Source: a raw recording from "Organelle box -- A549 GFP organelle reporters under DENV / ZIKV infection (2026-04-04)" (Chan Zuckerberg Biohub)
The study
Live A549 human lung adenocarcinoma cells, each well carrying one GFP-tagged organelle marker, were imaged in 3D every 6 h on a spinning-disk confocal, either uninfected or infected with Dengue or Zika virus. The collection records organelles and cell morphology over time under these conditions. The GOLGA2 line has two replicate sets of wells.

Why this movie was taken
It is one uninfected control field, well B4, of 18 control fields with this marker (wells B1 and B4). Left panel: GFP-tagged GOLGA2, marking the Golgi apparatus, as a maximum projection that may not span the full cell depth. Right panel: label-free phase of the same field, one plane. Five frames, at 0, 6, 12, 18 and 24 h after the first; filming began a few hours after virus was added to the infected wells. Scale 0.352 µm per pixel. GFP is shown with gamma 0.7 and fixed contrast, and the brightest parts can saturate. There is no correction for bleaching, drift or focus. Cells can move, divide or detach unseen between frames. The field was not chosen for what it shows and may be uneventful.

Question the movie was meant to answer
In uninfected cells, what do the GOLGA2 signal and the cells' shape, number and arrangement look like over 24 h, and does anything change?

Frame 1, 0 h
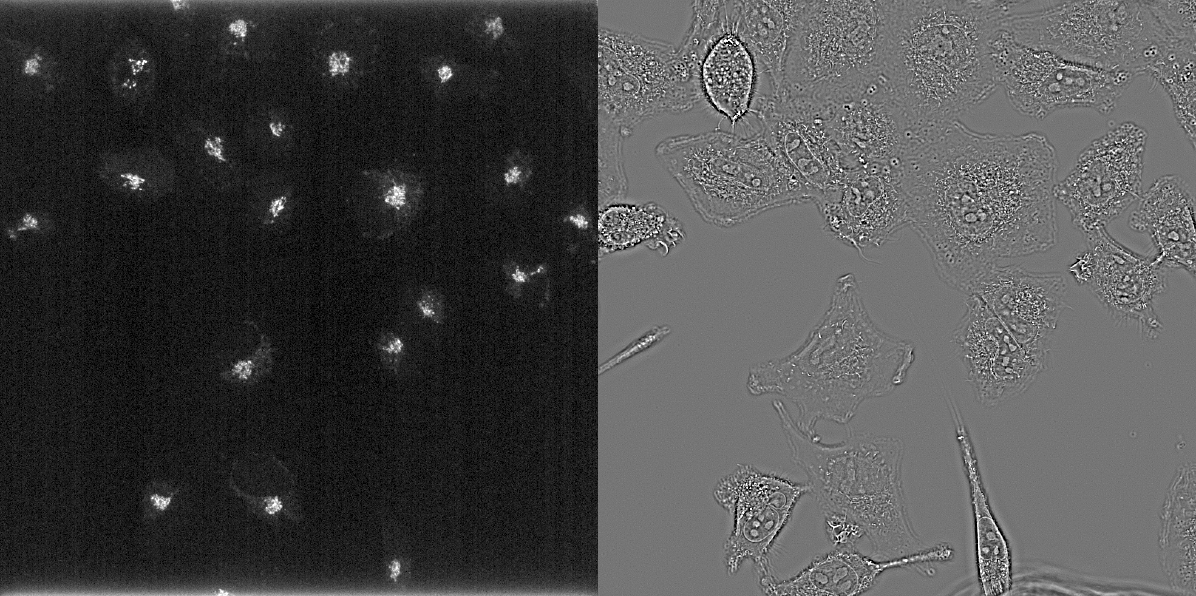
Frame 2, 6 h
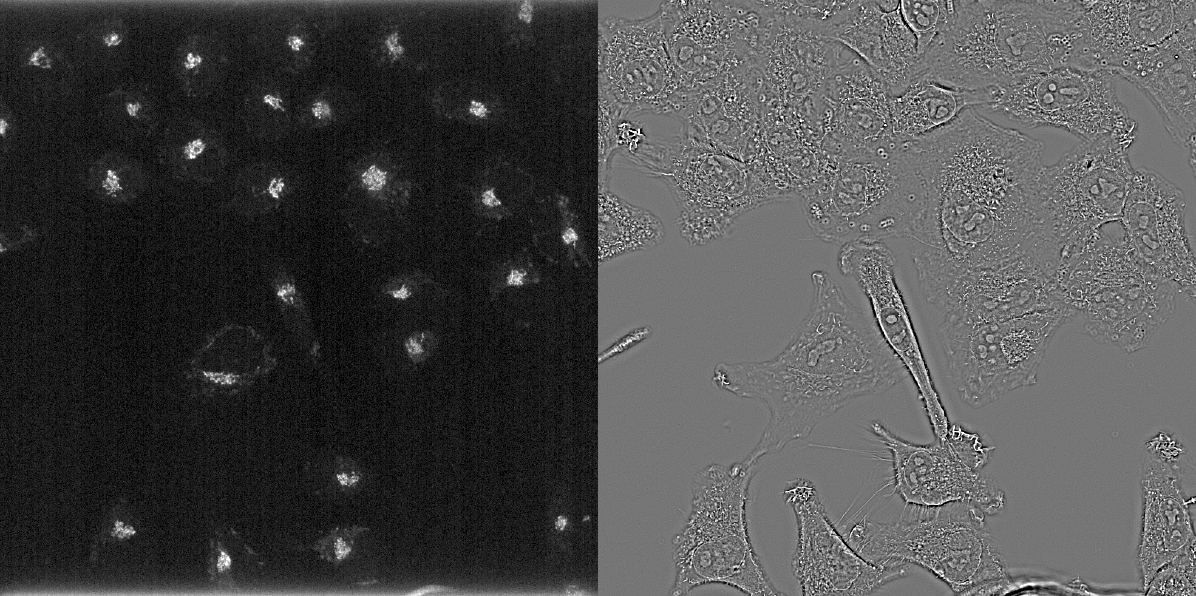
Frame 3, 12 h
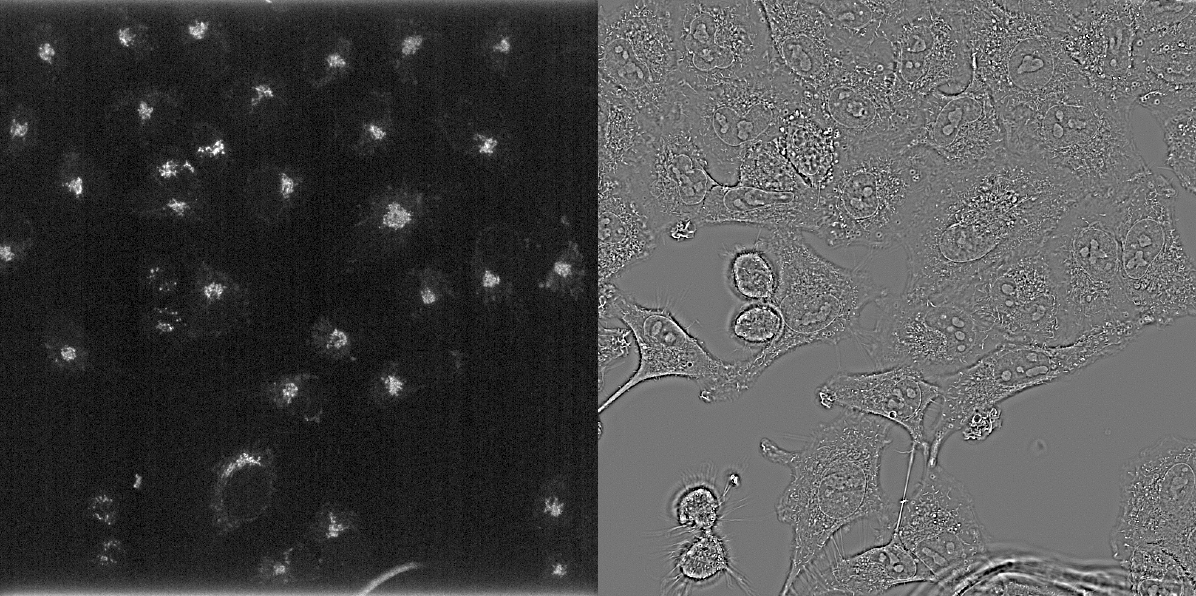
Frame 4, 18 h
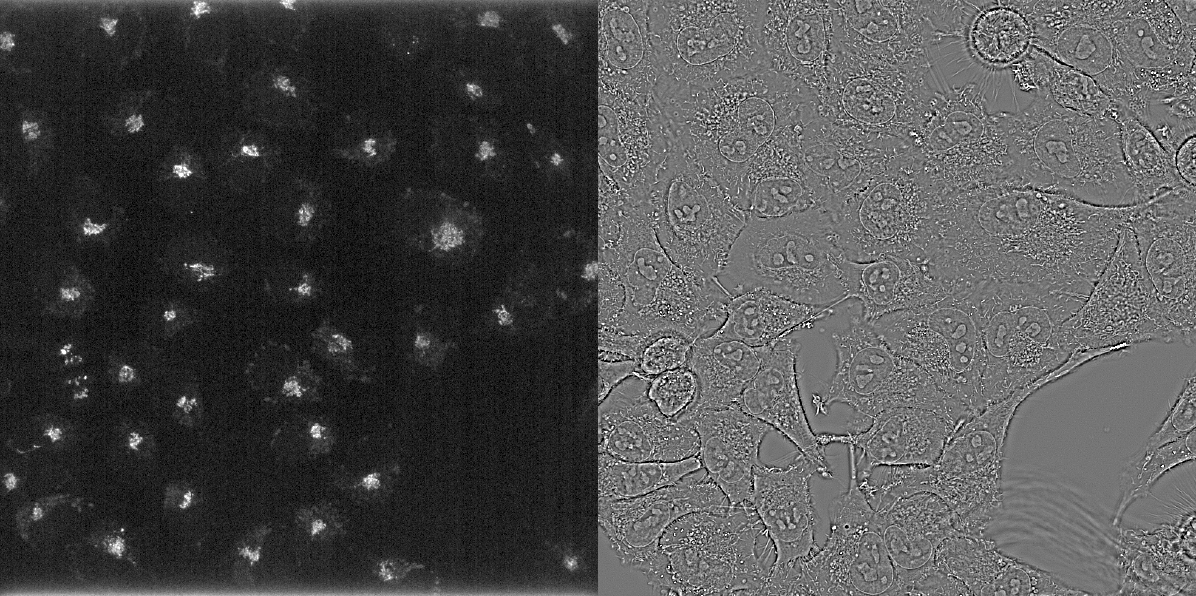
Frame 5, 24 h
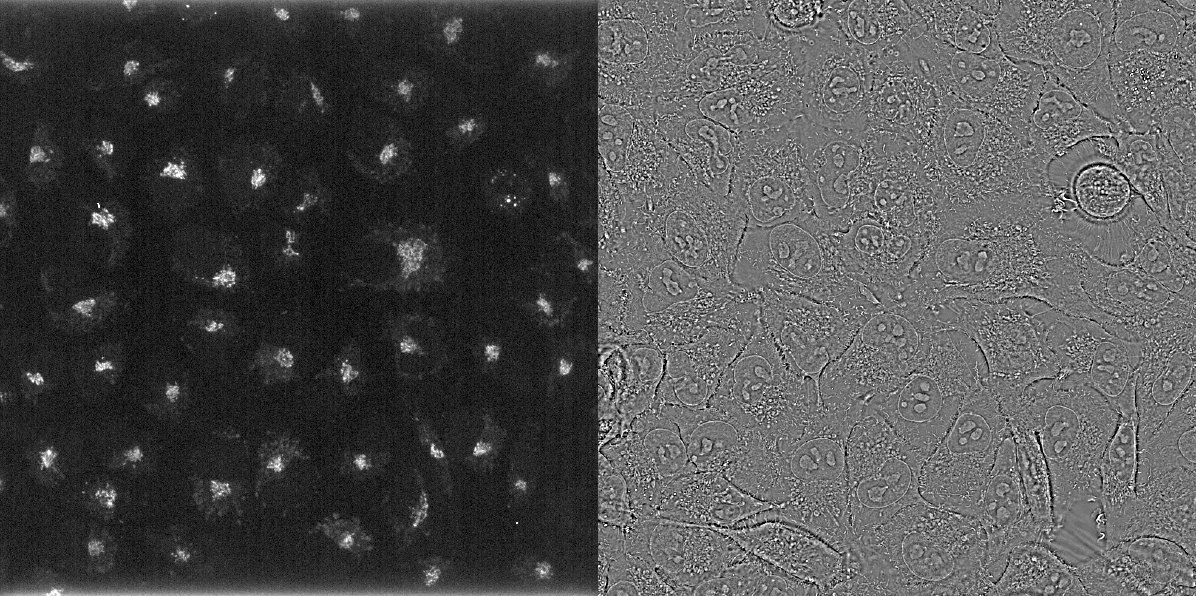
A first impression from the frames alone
A persistent, apparently undivided large cell loosens its Golgi into a broad meshwork. Seen: a dense cluster at 0 and 6 h becomes a broad, open meshwork at 18 and 24 h. Its half-maximum area rises from about 34 to 71 µm² while the typical Golgi does not grow. The cell stays flat, so this differs from the scattering in rounded cells. Inference: a polyploid or senescent state, a long G2, or flattening of the Golgi as neighbours pack in. A lower peak brightness also enlarges a half-maximum area, so part of the growth may be a change in signal distribution.

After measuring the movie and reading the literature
One large cell's Golgi widens over a day
In one large uninfected lung cancer cell that was not seen to divide, the Golgi spread over about one and a half times the area in a day without getting brighter in total, but most other cells followed blindly did not show such a large change, and the cause is unknown.

What would decide this cannot be run here: 3D volume and height of the Golgi, DNA content, cell-cycle stage. The test that could be run, a sample chosen without looking at the outcome, came out against a general effect. Of 24 automatic 12 h chains in four control fields, 12 grew and 12 did not; 6 grew by 1.4x or more. Single 6 h steps lean upward (median 1.13, 70 of 104 above 1, against 0.99 for random partners), a weak trend from links mostly not checked by eye.

The reported cell itself is real. It keeps one nucleus, is never seen rounded, and its Golgi widens at every step: half-maximum area 34 to 72 µm², while other Golgis keep a median of 16-20. Part of this is a falling peak. Peak-free areas grow 1.3-1.7x at a flat projected signal. Some measures do not agree: the brightest area shrinks slightly, the area including the faint halo shows no net growth, and the radius of gyration is flat until 18 h. So the dense core spreads and dims inside a halo that was always wide. The core does not become more open: filled fraction and relative texture do not rise. The change is already under way at 6 h.

Two further cells in another well followed a similar course, 25 to 47 and 21 to 40 µm². I chose both because they ended broad, so they show that the course can recur and not how often. One began with an ordinary Golgi and one faced a free gap, so neither great size nor crowding seems necessary. Another large flat cell in the main field did not widen over 12 h.

The images are maximum projections that may miss depth. A thick Golgi that flattens would look wider and dimmer, so flattening and lateral growth cannot be told apart, and a constant projected sum does not prove constant mass. Saturation at 0 h works against the effect. Defocus alone fits poorly, because texture persists.

The cause is untested. I favour spreading during a long undivided interphase in some cells (40%); polyploidy or senescence, ordinary S/G2 extension and chance fluctuation remain open. The record has no paper. The nearest opened paper, PMC7290758, shows Golgi spread rising through S and G2 in RPE1 cells, round the nucleus. What remains new is small: three A549 cells whose spread Golgi stays one patch beside the nucleus.

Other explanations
1. Polyploid or senescent state: 20%. For: the target has 2-3 times the typical Golgi signal in every frame. Against: its nucleus, by eye at 24 h (about 65 x 46 px, roughly 290 µm²), is only modestly larger than one neighbour's (about 40 x 60 px, roughly 230 µm²) with an ordinary Golgi. DNA content and senescence untested.
2. Ordinary S/G2 Golgi extension: 15%. For: published widening before division. Against: published form wraps the nuclear rim; here the bright mass remains one patch and no mitosis is seen.
3. Chance shape fluctuation, highlighted by picking the largest Golgi: 10%. For: blind 12 h ratios range from 0.59 to 2.27. Against: monotonic in all three cells, but two were chosen by end state.
4. Focus, depth, bleaching or half-maximum artefact as the whole cause: 10%. It clearly inflates the 2.1x. Against: fixed-level areas grow although dimming would shrink them.
5. Neighbours packing in: 5%. Against: the uninfected_8 cell widens facing a free gap; the packed neighbours' median does not widen.

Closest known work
PMC7290758 (opened; passages only): in RPE1 cells the Golgi is compact in G1, its spread rises progressively through S and G2 along the nuclear envelope, and it compacts again before mitosis. Same: progressive Golgi spreading over hours in undivided cells. Different: RPE1, extension round the nucleus, known cell-cycle stage. What is left as new is only that in three A549 cells the spread stays a single patch beside the nucleus with a nearly constant projected signal.
PMC13225716 (opened; passages only): A549 Golgi is predominantly organised and stays intact on loss of adhesion; no day-long course in the passages read.
Not opened, abstracts only: PMC10941482 and PMC9263219 (ribbon unlinking in G2 is needed for mitosis); PMC10709147 (COPI inhibition disperses the Golgi of senescent cells); PMC13145362 (review, Golgi remodelled in senescence).

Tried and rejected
First linking attempt gave only six full chains, with drift estimates at the search limit and at least one passing through a rounded cell; replaced by outcome-blind links gated on position and signal. The gate still admits wrong partners: one chain that passes through the rounded cell remains among the 24. Start-selected tracking of the five highest-signal Golgis per field was laid out, but most could not be followed for 24 h by eye, so no count is given. A large cell in uninfected2_7 looked like a counterexample (22.1, 22.6, 25.6 µm² at 0-12 h) but probably divided by 18 h. 'Opens its mesh' rejected. 'Undivided cells in general double their Golgi footprint', my first reading, was withdrawn after a check.

